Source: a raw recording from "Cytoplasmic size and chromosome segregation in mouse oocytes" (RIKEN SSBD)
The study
The authors artificially decrease or enlarge the cytoplasm of mouse oocytes, film them alongside controls, and test whether cytoplasmic size affects the meiotic spindle, the chromosomes and anaphase entry.

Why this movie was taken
It is one recording of a collection made to compare oocytes of different cytoplasmic size in meiosis I. Whether this oocyte is halved, doubled or control was not recorded, nor was its stage at the first frame. Left: confocal fluorescence, maximum projection of 11 planes 4 µm apart; green (EGFP) is probably spindle microtubules and magenta (mCherry) probably chromosomes, both inferred because the archive names no markers. Right: transmitted light, middle plane only. Field 53 µm, 0.119 µm per pixel; 161 frames about 5.17 min apart, 0 to 826.8 min. Forty-two frames are missing and black. Whole-field jumps are probably the microscope re-centring on the chromosomes. Images are smoothed with gamma 0.8 and fixed contrast per channel; bleaching is uncorrected, and a weak channel may show mostly background. The projection hides depth. The recording was not chosen for what it shows and may be uneventful.

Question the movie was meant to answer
How do the spindle and chromosomes of this oocyte change over the recording, and does chromosome segregation occur, when, and how?

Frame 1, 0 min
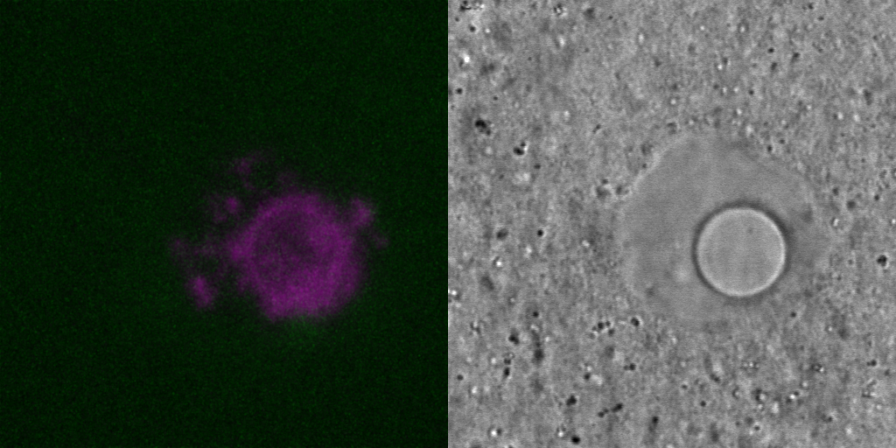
This is a fully grown mouse oocyte still arrested in prophase of meiosis I: its nucleus, the germinal vesicle, is intact, a smooth clear compartment about 24 µm across, set in granular cytoplasm and holding one round nucleolus of about 10 µm. The probable chromosome marker forms a shell around that nucleolus, with a few separate clumps elsewhere in the nucleus. Chromatin gathered around the nucleolus resembles the "surrounded nucleolus" state, which in other work marks transcriptionally quiet oocytes competent to mature. The probable microtubule marker shows no spindle, only a faint diffuse signal close to background, as expected while the envelope keeps the chromosomes apart from most cytoplasmic tubulin.

Normally, rising Cdk1 activity breaks down the envelope and condenses the bivalents. Microtubules then assemble around them from many acentriolar organizing centres and become bipolar over hours. Once the spindle checkpoint is satisfied, APC/C activation lets separase cleave arm cohesin, homologs part, and one set leaves in a small polar body.

The experiment asks whether cytoplasmic volume, which dilutes or concentrates nuclear and checkpoint factors, alters spindle building, chromosome alignment and anaphase timing. The cell edge lies outside this field, so the frame cannot tell whether this oocyte was halved, doubled or left alone.

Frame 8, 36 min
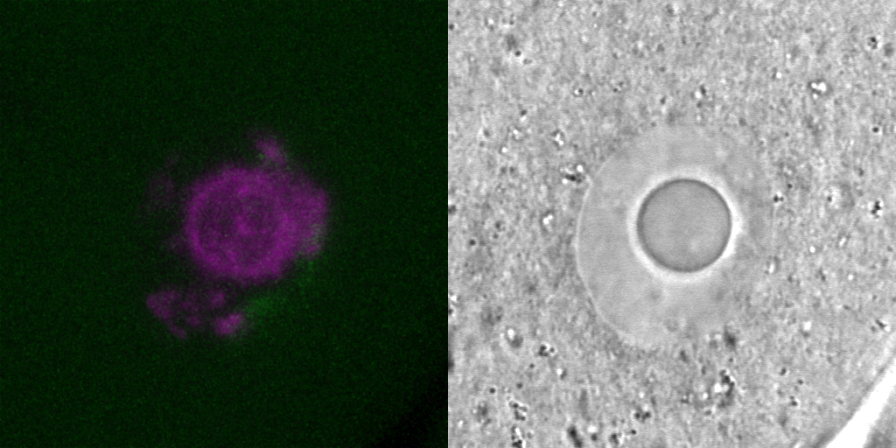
The oocyte is still in prophase of meiosis I: the germinal vesicle remains a clear compartment, about 25 µm across, that excludes granular cytoplasm, and its nucleolus persists. Chromatin still surrounds the nucleolus, while the outlying clumps change arrangement, probably through nuclear rotation and chromatin movement. Individual condensed bivalents cannot be distinguished. The nucleolus's reversed contrast reflects focus.

The probable microtubule marker forms a faint patch along the nuclear side facing the nearby cell edge. It was barely detectable there at first and recurs in later frames, although its strength varies. This probably represents perinuclear microtubules around acentriolar organizing centres, which in other mouse oocytes gather at the nucleus before envelope breakdown. No spindle has formed.

The cell edge has entered the field while the nucleus stays near its centre, so the nucleus probably moved toward the cortex, though a focal shift or cell rotation could contribute. This short arc, about 30 µm from the nuclear centre, cannot establish oocyte size.

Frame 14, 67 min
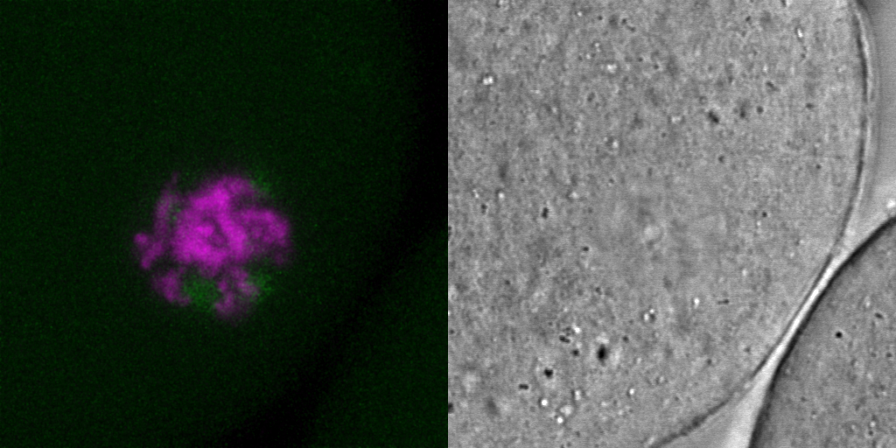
The oocyte has resumed meiosis: germinal vesicle breakdown occurs between 47 and 62 min, across the missing frames. At 47 min, the nuclear compartment and nucleolus are still present. By 62 min, granular cytoplasm occupies their place, and the chromatin shell has collapsed inward. The fluorescence projection shows this collapse too, so a focus shift alone cannot explain it.

Cdk1 activity probably disassembled the lamina and nucleolus, removing the scaffold that spread the chromatin. The chromosomes now form a brighter, lumpy cluster about 18 µm across, consistent with condensation and compaction, although individual bivalents remain unresolved.

The probable microtubule marker forms faint patches at the cluster's margin and in gaps between chromosomes. They probably mark organizing centres and early microtubules reaching the chromosomes, but no bipolar spindle is present.

More of the cell edge is visible, with broad curvature. Contact with a neighbouring cell may flatten it, so oocyte size remains unsettled.

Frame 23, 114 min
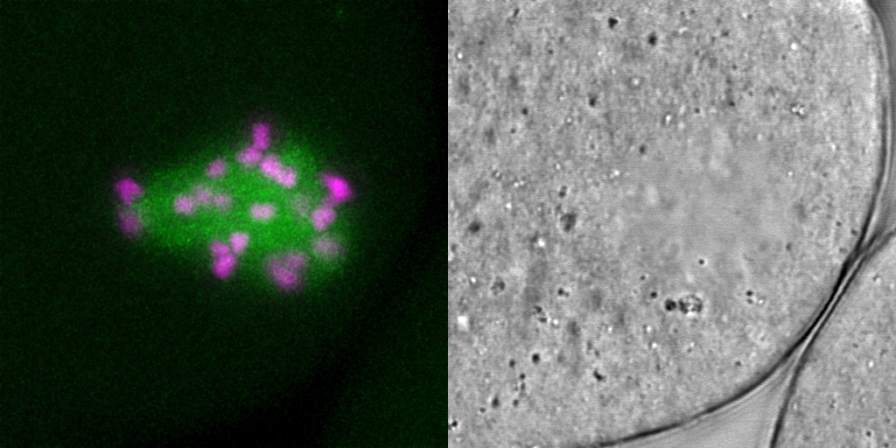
The oocyte is now in prometaphase I: it is assembling a microtubule mass among its chromosomes, and that mass is starting to elongate. At 72 min the chromatin is still a joined cluster, but by 93 min it has resolved into compact, separate bodies, probably condensed bivalents, although overlap prevents a reliable count. The microtubule marker strengthens sharply from 72 to 98 min, its total signal rising about tenfold, and continues to grow more slowly to 114 min, filling the spaces between them. Ran-GTP around chromatin and organizing centres probably drive this nucleation. Granules become sparse there, suggesting that the growing array excludes organelles.

Many chromosomes move outward to the array's margin, probably pushed by microtubules and chromokinesins. The rounded mass, about 20 µm across at 103 min, is roughly 25 by 17 µm by 114 min, tapering toward the cell interior. This may be the start of bipolarization, but two focused poles are not evident. Chromosomes at opposite ends are unaligned rather than segregating, because no metaphase plate preceded them.

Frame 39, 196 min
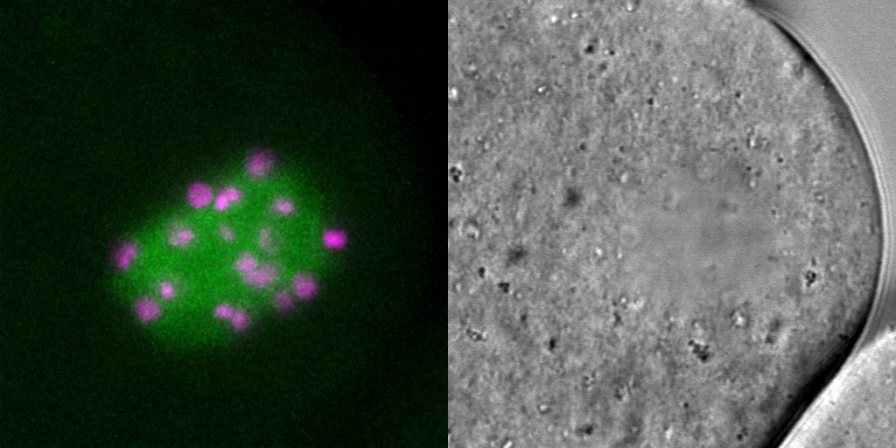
The oocyte remains in prometaphase I, redistributing individual bivalents over a microtubule array that has not yet become a stable bipolar spindle. By 140 min the clustered chromosomes have spread into roughly 18 to 20 compact bodies, consistent with the mouse's 20 bivalents, many of them along the array's margin. Outward pushing by chromokinesins and growing microtubules probably carries them there, while few kinetochores yet hold stable end-on attachments.

The array lengthens to about 30 by 17 µm by 140 min, then changes orientation and becomes broader and shorter by 196 min, without focused poles. This weakens my suggestion that the elongation at 114 min began lasting bipolarization; an unstable balance of sliding motors is plausible, though tilting in depth could also shorten the projected outline.

The array still excludes granules and shows no clear net approach to the cortex. About 2.3 h after envelope breakdown, chromosomes remain scattered along its whole length, with neither a metaphase plate nor segregation.

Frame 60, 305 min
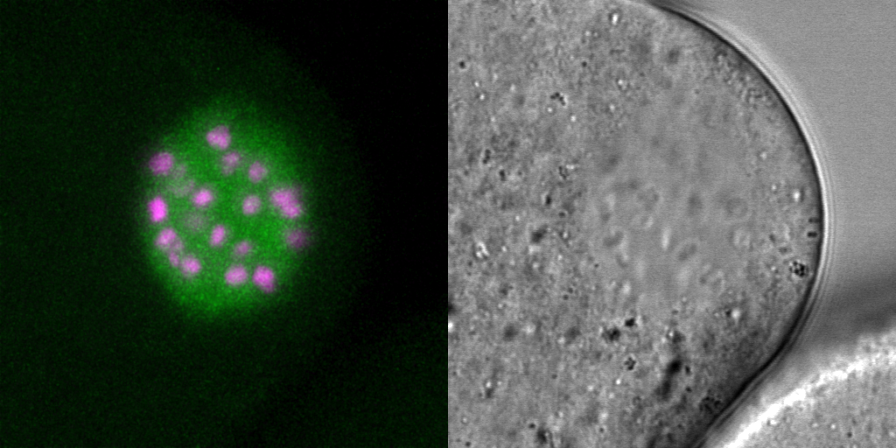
The spindle is now probably becoming bipolar, and its bivalents are starting to gather toward the middle. At 196 min chromosomes spanned about 25 µm along the array, reaching or overhanging its margins. By 248 min one end is clear of them; the other clears between 269 and 289 min. At 305 min they occupy a 17 µm band within an array about 27 by 19 µm, leaving blunt, chromosome-free microtubule ends.

Kinesin-5 sliding and sorting of organizing centres probably build these ends, while polar ejection forces and kinetochore motors bring the bivalents inward. Tilting could shorten the projected spread, but emptying of both ends favours real congression.

The long axis settles nearly parallel to the nearby cortex. The array's centre lies about 17 µm from that edge, versus 24 µm at 196 min, mostly changing by 248 min; migration or cell rotation could explain this. About 4 h after envelope breakdown, the oocyte remains in prometaphase I, with neither a tight plate nor homolog segregation.

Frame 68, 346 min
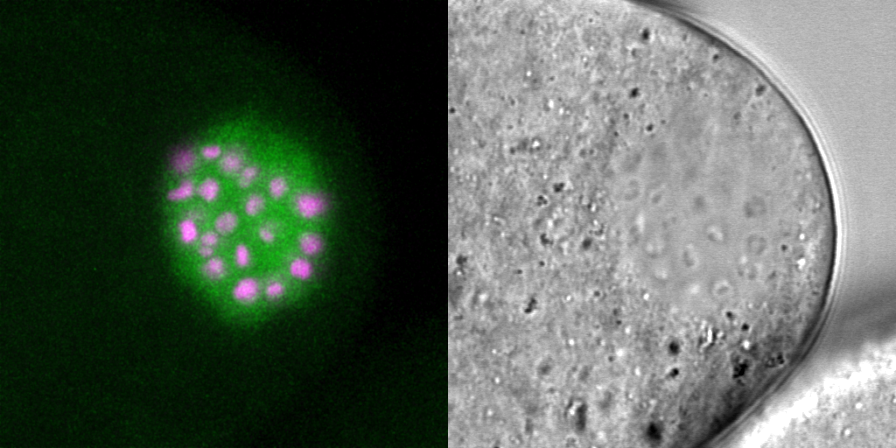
The oocyte remains in prometaphase I, with congression apparently stalled: its bivalents shuffle within a broad central zone instead of tightening into a plate. They still span roughly 17 to 18 µm along an array of about 27 by 19 µm. Around 326 min, several briefly lie near one end on the side facing the cell interior. By 331 min, the chromosome-free ends lie obliquely across the array, suggesting axis rotation or tilt. The gathering I described at 305 min has therefore not continued.

About 20 bodies can be distinguished at 346 min, as expected for intact bivalents, and no two sets are separating. Many lie at the array's margins, with others across its face, perhaps as a loose version of the prometaphase belt known from other mouse oocytes. Polar ejection forces probably hold them there while unstable kinetochore attachments are repeatedly corrected. About 4.7 h after envelope breakdown, the array shows no clear further approach to the cortex.

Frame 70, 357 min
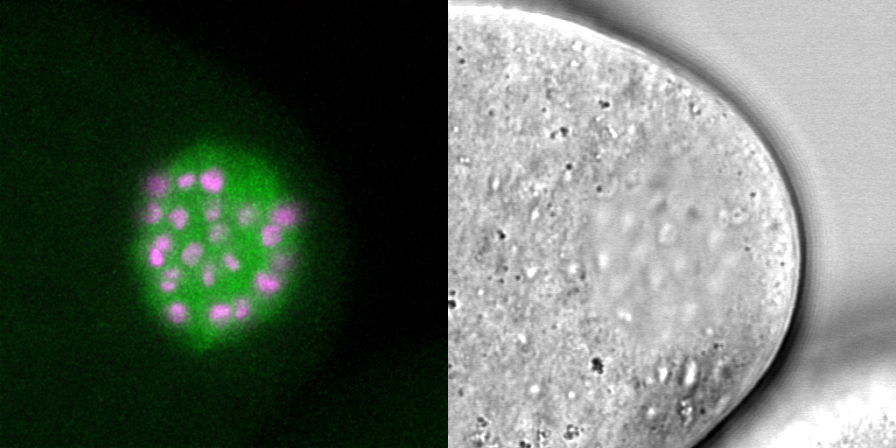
The oocyte remains in prometaphase I, and its bivalents make only short local movements of about 1 to 2 µm while largely keeping their neighbours. They still spread over about 18 µm of an array roughly 26 by 19 µm, with many at its margins, so the stalled congression I described at 346 min continues. Motions this small suit bivalents held by opposing microtubule forces and unstable kinetochore attachments, rather than a directed run toward a plate.

Some bodies change between single and two-lobed shapes: one near the interior-facing margin is double at 346 min, single at 351 min and double again at 357 min. It is probably one bivalent turning or being briefly stretched between its homologs, or two overlapping bivalents. Its reversal argues against homolog separation.

The array's centre stays about 16 to 17 µm from the nearby cortex, showing no clear migration. The altered granule pattern and bivalent contrast probably reflect a change in focal plane.

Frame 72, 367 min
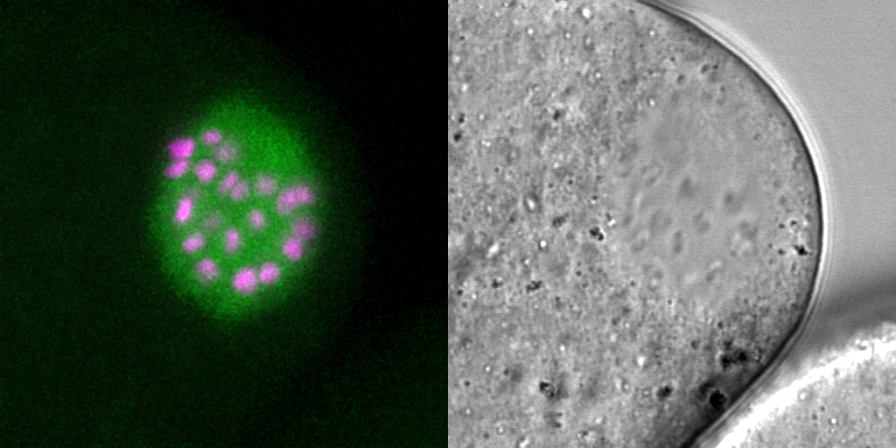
The oocyte remains in prometaphase I about 5.2 h after envelope breakdown, with its bivalents still making local adjustments and not congressing. They spread over about 18 to 19 µm of an array still near 26 by 19 µm, and most keep their neighbours between 362 and 367 min. About 20 bodies remain distinguishable, so the set appears unseparated.

Near the upper end, bivalents sit closer to the interior-facing margin and leave a wider cap of bare microtubules on the cortex-facing shoulder. One probably shifts about 3 µm while dimming, so rotation or movement in depth could explain part of this.

On the cortex-facing margin, a bright, elongated body juts out at 362 min but lies farther inward as a two-lobed body by 367 min. Other elongated bivalents point in different directions, suggesting that their kinetochores are not yet uniformly pulled along one spindle axis. The array has not clearly migrated, remaining about 16 µm from the cortex.

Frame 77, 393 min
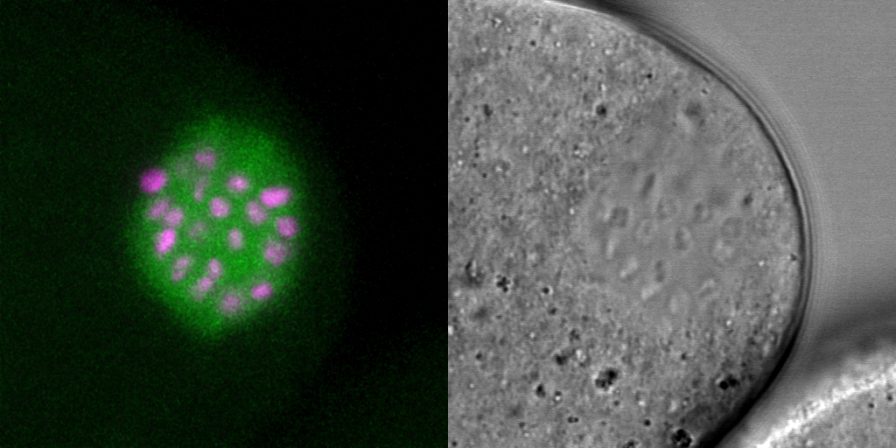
The oocyte remains in prometaphase I about 5.6 h after envelope breakdown, with its bivalents redistributing but not forming a plate. At 372 min they briefly draw in, spanning about 18 µm and leaving wide bare microtubule caps at both ends. By 393 min they spread over about 20 µm again and partly refill the cortex-facing shoulder, so that clearing did not last. Turning of the array could contribute, and the missing frames prevent tracing each bivalent.

About 20 bodies remain, arguing against homolog separation. Several central bodies lengthen near the array's long axis at 372 min, perhaps as homolog kinetochores are pulled toward opposite ends, but orientations are mixed again by 393 min. One bright body now protrudes beyond the interior-facing margin, probably still poorly attached or pushed outward.

The array keeps its size, about 26 by 19 µm, and stays about 16 µm from the cortex. In other mouse oocytes, anaphase commonly comes later than this, so this stage alone does not indicate arrest.

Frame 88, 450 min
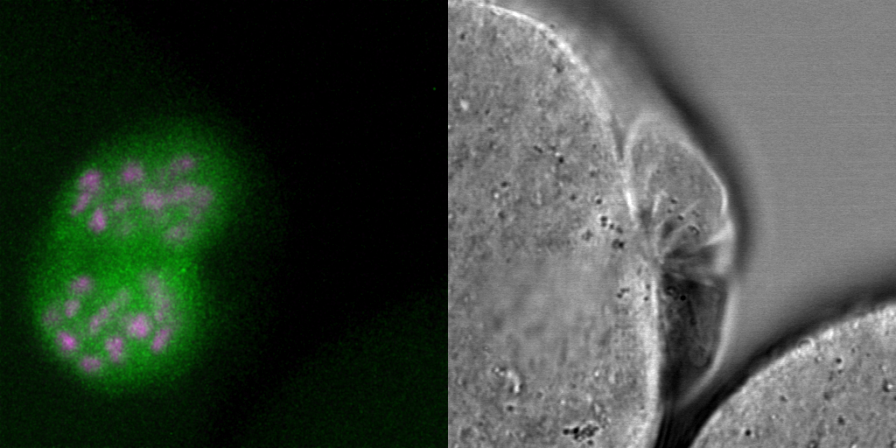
The oocyte enters anaphase I between 439 and 444 min, about 6.5 h after envelope breakdown. From 403 to 429 min, many bivalents elongate in similar oblique directions and gather into a band about 13 to 16 µm deep, suggesting tension across paired kinetochores. By 439 min they have loosened to about 16 µm, so no tight plate precedes separation.

At 444 min the roughly 20 bright bodies give way to more than 30 smaller, dimmer ones scattered over the spindle, as expected when separase cleaves arm cohesin and homologs come apart. The array is still about 26 µm long, so the homologs part before the spindle lengthens. By 450 min two chromosome sets lie about 15 µm apart, and the array has lengthened to about 32 µm with a notch between them. Overlap prevents verifying equal segregation.

The array's centre had edged about 2 µm closer to the cortex by 444 min, where the surface was still smooth. By 450 min a folded outpocket lies beside the notch, nearly free of chromosomes but carrying the diffuse microtubule marker. It is probably the first polar-body protrusion; in other mouse oocytes this begins after anaphase onset and not before [PMC6168559]. Completed cytokinesis is not shown.

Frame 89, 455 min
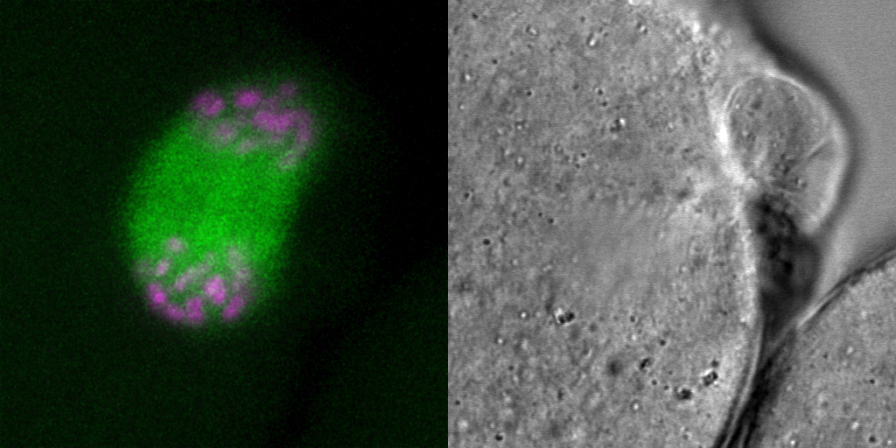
The oocyte is clearly in anaphase I: its chromosome sets have moved from about 15 to 20 µm apart in 5 min. The chromosome-free gap between them roughly doubles to about 10 µm, with no obvious lagging chromosomes, and each set gathers tighter at its end, so homologs are being segregated. Overlap still prevents a count.

The microtubule array does not lengthen further but shortens from about 32 to 27 µm, while its bare caps disappear. The chromosomes have therefore mostly travelled to its ends, probably by kinetochore fibres shortening and polar microtubules disassembling, though tilt could hide some elongation. The microtubule marker instead brightens between the sets and fills the notch, which was therefore not lasting furrow ingression. Falling Cdk1 activity probably lets PRC1 and kinesins bundle overlapping microtubules into a central spindle.

The cortex continues to bulge beside the spindle. The folded outpocket now has a smooth dome, and the upper chromosome set overlaps the dome's base in projection. This fits one spindle end beginning to move into the protrusion, but most of the dome contains no chromosomes, so a completed polar body is not yet shown.

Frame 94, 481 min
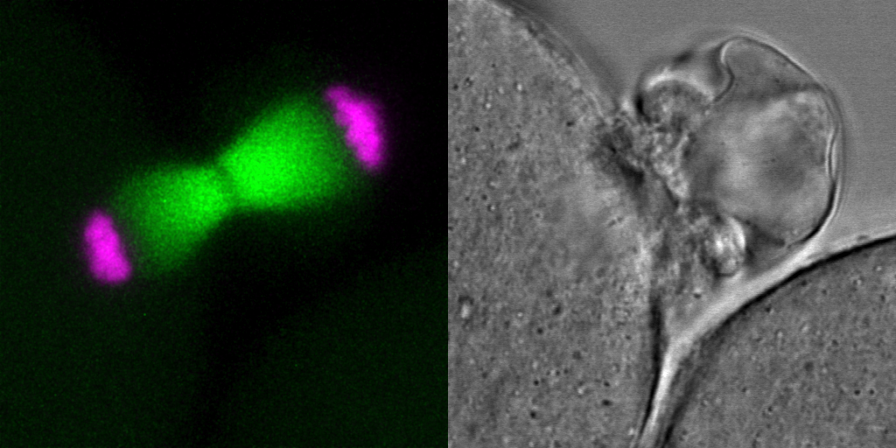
The oocyte is in late anaphase to telophase I and is extruding its first polar body. Between 455 and 481 min, across missing frames, the chromosome sets move from about 20 to 33 µm apart. Anaphase B sliding and elongation probably drive much of this, with cortical outpocketing adding to it. Each set is now a compact bar about 9 to 11 µm long, with individual chromosomes unresolved and none visibly lagging; equal segregation remains unverified.

The outer set lies inside a rounded protrusion about 18 µm across, while the inner set remains in the oocyte. The spindle now crosses the cortex and pinches to about 6 µm at the protrusion's neck, as expected if an actomyosin ring is constricting the central spindle. A thin dim line crosses this waist, probably the dense antiparallel overlap of a forming midbody. Microtubules still bridge it, so abscission is not shown.

The axis has turned by about 45° from its cortex-parallel course, through spindle or cell rotation. Folded membrane remains around the protrusion, supporting the reading that the outpocket at 450 and 455 min was the nascent polar body, which one spindle end then entered.

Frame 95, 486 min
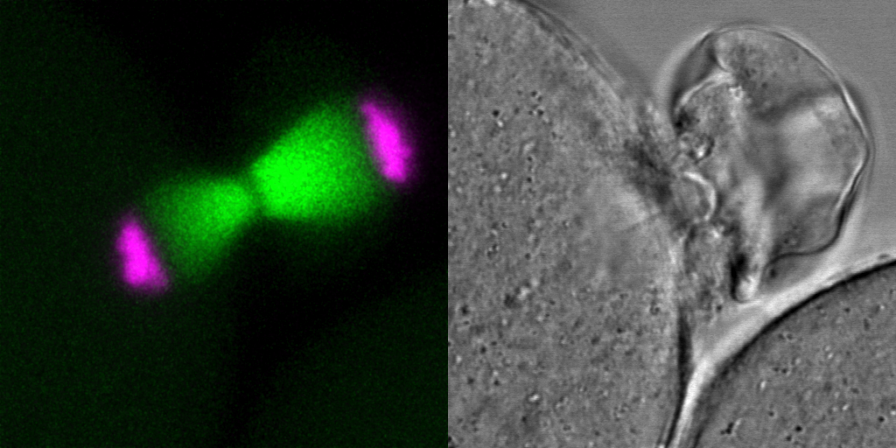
The oocyte is in telophase I, and its spindle has stopped separating the chromosome sets while cytokinesis continues: the sets stay about 33 µm apart, but the microtubule waist at the polar-body neck narrows from about 6 to 4 or 5 µm. A constricting actomyosin ring probably squeezes the central spindle, and the plateau suggests that anaphase B sliding is largely over. A dim band still crosses the waist, supporting a forming midbody, where dense antiparallel overlap often excludes label. Microtubules still reach both sides, so abscission is not shown.

The microtubule marker brightens in the polar-body half and is weaker in the oocyte half, especially near the chromosomes. Unequal microtubule retention could explain this, but differences in depth could too. Both chromosome sets remain compact, with none visibly lagging between them.

The protrusion's folded surface reshapes within 5 min, probably through cortical contractility and membrane blebbing, with rotation or focus contributing. The paired shift of spindle and cell is recentring or drift, not migration.

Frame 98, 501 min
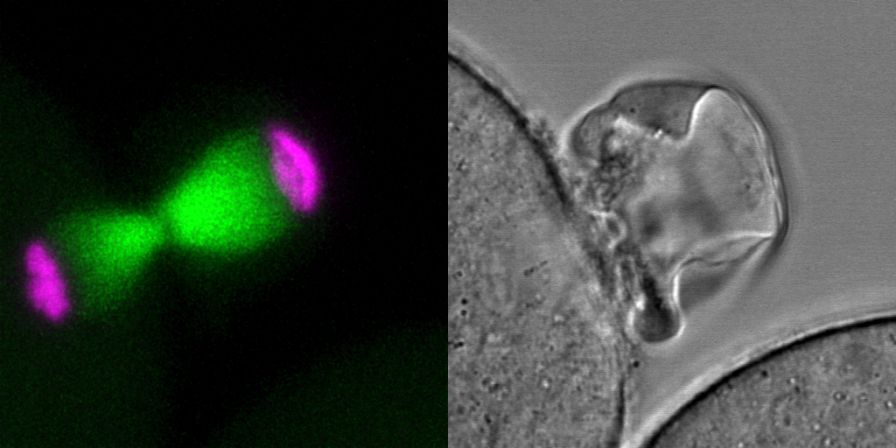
The oocyte is still in telophase I, holding its segregated chromosome sets about 33 µm apart. This supports the end of anaphase B sliding. The microtubule waist at the polar-body neck stays near 4 µm with its dim band, so any further constriction is slight, and bridging microtubules mean abscission is still not shown. Both halves of the spindle are brightest near the waist and fade toward the chromosomes, as expected if PRC1-type bundling stabilises the central overlap while other microtubules disassemble.

The polar-body set changes from a solid bar into a curved plate with a brighter outer rim and a dimmer inner part. It probably tilted to show a disc or ring of chromosomes, although loosening is possible; the oocyte set remains a compact bar.

The polar body's largely clear, granule-poor surface rounds out at 496 min, then folds deeply and forms a basal knob by 501 min. Such rapid reshaping suits cortical contraction and blebbing, though rotation or focus could contribute.

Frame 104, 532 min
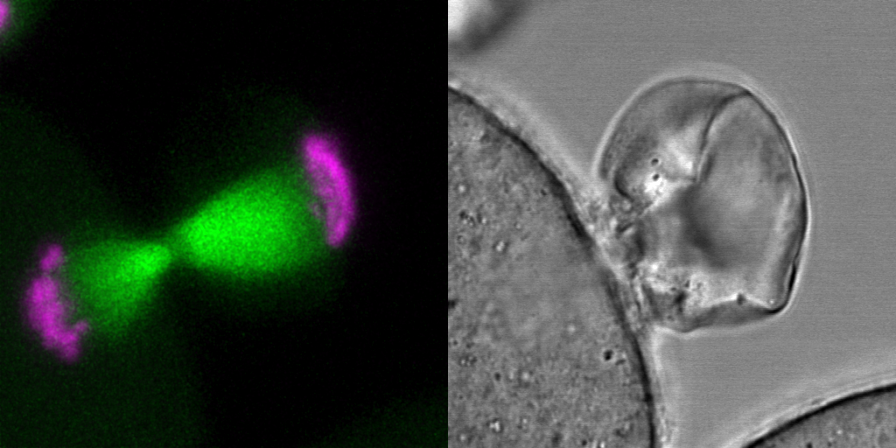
The oocyte is in late telophase I, and its segregated chromosome sets are now loosening while cytokinesis continues. The microtubule waist at the polar-body neck narrows from about 4 to 3 µm and keeps its dim band, consistent with a maturing midbody; microtubules still bridge it, so abscission is not shown. The sets drift only slightly farther apart, from about 33 to 35 µm, so anaphase B is slow rather than completely over.

The oocyte set widens from about 10 to 13 µm from 517 min, and by 527 min the compact bar has become lumpy, with separate bodies emerging. Falling cohesion between neighbouring chromosomes as they leave the packed telophase state is plausible. In other mouse oocytes chromosomes stay condensed and pass directly into meiosis II, so this may be its first sign, though tilt could contribute. The polar-body set spreads similarly into a thin arc beneath the outer cortex.

The polar body reabsorbs its basal knob and becomes broader, about 25 by 30 µm, while its surface continues to fold.

